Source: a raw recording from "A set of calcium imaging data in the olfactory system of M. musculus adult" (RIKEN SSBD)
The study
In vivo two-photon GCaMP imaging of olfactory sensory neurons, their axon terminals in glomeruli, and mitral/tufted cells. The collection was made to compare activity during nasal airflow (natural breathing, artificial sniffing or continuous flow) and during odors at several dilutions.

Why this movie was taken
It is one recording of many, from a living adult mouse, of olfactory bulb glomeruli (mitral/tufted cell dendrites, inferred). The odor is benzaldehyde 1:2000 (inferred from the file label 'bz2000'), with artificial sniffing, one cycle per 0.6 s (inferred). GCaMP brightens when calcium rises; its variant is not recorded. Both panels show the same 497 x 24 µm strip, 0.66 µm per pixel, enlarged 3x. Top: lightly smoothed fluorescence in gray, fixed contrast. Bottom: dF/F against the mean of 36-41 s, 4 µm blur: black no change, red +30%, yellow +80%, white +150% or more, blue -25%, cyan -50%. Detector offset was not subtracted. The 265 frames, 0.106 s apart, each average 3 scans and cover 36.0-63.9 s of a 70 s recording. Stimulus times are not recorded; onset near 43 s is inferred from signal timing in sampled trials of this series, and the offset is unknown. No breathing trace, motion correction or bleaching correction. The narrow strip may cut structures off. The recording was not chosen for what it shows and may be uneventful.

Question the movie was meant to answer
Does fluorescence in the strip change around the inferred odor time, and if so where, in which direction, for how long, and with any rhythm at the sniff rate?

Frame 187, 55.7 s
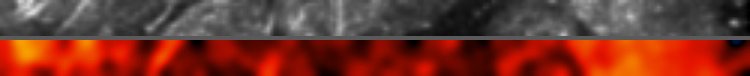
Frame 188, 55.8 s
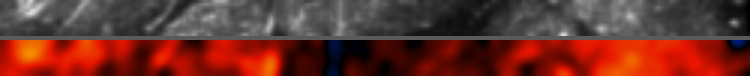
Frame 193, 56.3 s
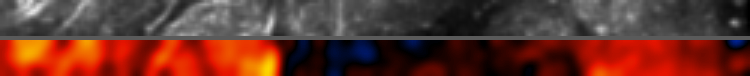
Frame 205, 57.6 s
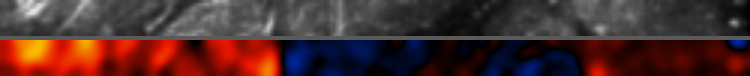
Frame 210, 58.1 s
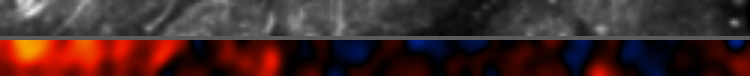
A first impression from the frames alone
The first glomerulus falls with the others at offset, then re-excites for four sniff-like pulses. Its tufts drop to about 11-14% by 55.7 s, climb again to about 39% at 56.0 s, and peak near 49% at 56.5 s, 48% at 57.0 s and 27% at 57.7 s before reaching rest. The neighbour stays around rest meanwhile. Simple GCaMP decay is monotonic and cannot give a fall followed by a larger rise. Possible causes are a sniff skipped or altered at valve closure, residual odor reaching only the most sensitive receptor, or an OFF response from release of inhibition. The territory that responded first also ends last, which fits a sensitive input following falling concentration.

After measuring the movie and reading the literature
One glomerulus re-fires with sniffs after odor ends
In a single recording, when the odor apparently ended, all four odor-driven glomeruli measured in the strip lost their large sniff pulses; about one sniff later only the one that had responded first pulsed strongly again, for three sniffs and a weak fourth, and why it did so could not be tested.

The cause cannot be tested here: there is no odor, valve, flow or sniff trace, and no second odor trial. What follows is one event in one trial.

Each glomerulus pools input from one receptor type, and under artificial sniffing its mitral/tufted dendrites pulse every 0.6 s. The first glomerulus on the left (G1) lights up one or two frames before the rest at 43.2 s and pulses through the odor while slowly declining. At about 55 s all four odor-driven glomeruli measured lose their large pulses.

G1 misses its pulse near 55.4 s and falls to a quarter of its last odor peak. It then gives three strong pulses (55.97, 56.50, 57.03 s) and a weak fourth (57.66 s) before rest. The rise is four times the largest baseline excursion. It is present in 9 of 9 blocks inside G1 and in 0 of 63 outside, and covers the territory that responded first (r=0.93 for x<430 px, 0.76 overall). Colour values agree with the reader's. Motion, saturation and repeated frames do not explain it. Averaging three scans blurs time by 0.1 s but cannot create a 0.5 rise in one glomerulus; the excerpt spans the whole event; the narrow strip may hide similar events elsewhere.

Was a sniff skipped? Probably not. In the gap cycle the adjacent glomerulus keeps sniff modulation of its pre-odor size and phase, with a bump in 10 of 10 blocks. The raw bump is only a shoulder, however.

The four rebound pulses stay near the sniff clock but rise 0.05-0.12 s early, which a falling baseline does not produce. Two results speak against a simple local story: the far-right glomerulus has faint early bumps in the same cycles, and in the airflow trial the neighbour also moves a few hundredths of a second earlier at offset, so changing flow may explain part of the shift. That trial shows no rebound, 0 of 1.

I favour residual odor reaching the most responsive channel after a one-sniff gap (about 50%, inferred), though early pulses of near-full height fit it poorly. A bulbar OFF response is next (about 30%). Odor measured at the nose and repeated trials would decide.

The record gives no paper; the likely source, Iwata and colleagues 2017, is known here only as a citation. Post-odor glomerular responses in mouse are published (PMC13066794), so this is a new case of a known kind. The excited, silent, re-excited sequence was not found in the open papers searched.

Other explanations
1. Circuit OFF response or release from inhibition, about 30%. For: strong in 1 of 4 glomeruli, early phase, others quiet, published OFF rebounds. Against: sniff-locked pulses need continuing drive; G1 was excited by the odor, not suppressed; faint G4 bumps in the same cycles. Untested: no interneuron or sensory-axon recording.
2. Recovery from adaptation or depolarisation block as concentration falls, about 10%. For: G1 had declined from about 2.2 to 0.7 during odor. Against: does not itself give the gap.
3. Skipped or altered sniff with odor remaining, about 8%. For: the large pulse is missing in 4 of 4 glomeruli. Against a skipped sniff: neighbour modulation of normal size in that cycle, 10 of 10 blocks. An altered sniff or flow change is not excluded: in the airflow trial the neighbour also moves earlier at offset, median 0.104 s to 0.046-0.095 s.
4. Motion, focus, bleed-through, averaging or display artefact, under 2%.
5. Slow GCaMP decay alone: excluded, the signal rises again.

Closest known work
Nearest: PMC13066794 (opened by passages), mesoscale imaging of mouse mitral/tufted glomerular dendrites. Same: glomerulus-specific activity after odor offset in the same compartment, including rebound after suppression, with offset timing checked by PID. Differs: OFF ensembles there are nearly exclusive of ON ensembles; here the first-activated glomerulus falls and re-fires in sniff-timed pulses. What is left as new is only that sequence, in one event.
PMC3578271 (opened by passages): OFF responses and post-inhibition rebound in juxtaglomerular cells; different cells, no excited-dip-excited sequence in the passages read.
PMC8059884 (opened by passages): inhalation-linked glutamate transients on mitral/tufted dendrites, some slow to return after offset; no dip and return in the passages read.
PMC11908152 (abstract only): non-monotonic concentration responses in mitral/tufted glomeruli; no offset sequence in the abstract.
PMC13116878 (opened by passages): airflow-driven glomerular activity; no offset event.

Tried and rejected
- Skipped sniff: made unlikely, not excluded. Phase continuity alone could not decide it, so single-cycle amplitude was measured; its 1 s window overlaps adjacent cycles.
- Motion, focus, repeated frames, saturation: not the cause.
- Strict confinement to G1: weakened by small G4 bumps.
- Free-running rebound: unlikely, pulses stay near the sniff clock.
- Apparent anti-phase between G1 and neighbour: largely pulse shape; the upstroke shift is 0.05-0.12 s, about half to one frame.
- Decay slope as cause of the early phase: simulated, under 0.01 s.
- G1 pre-odor phase as reference: unusable, scattered from -0.17 to 0.22 s.
- Positive control: the phase method recovers eight odor pulses within 0.04-0.07 s.

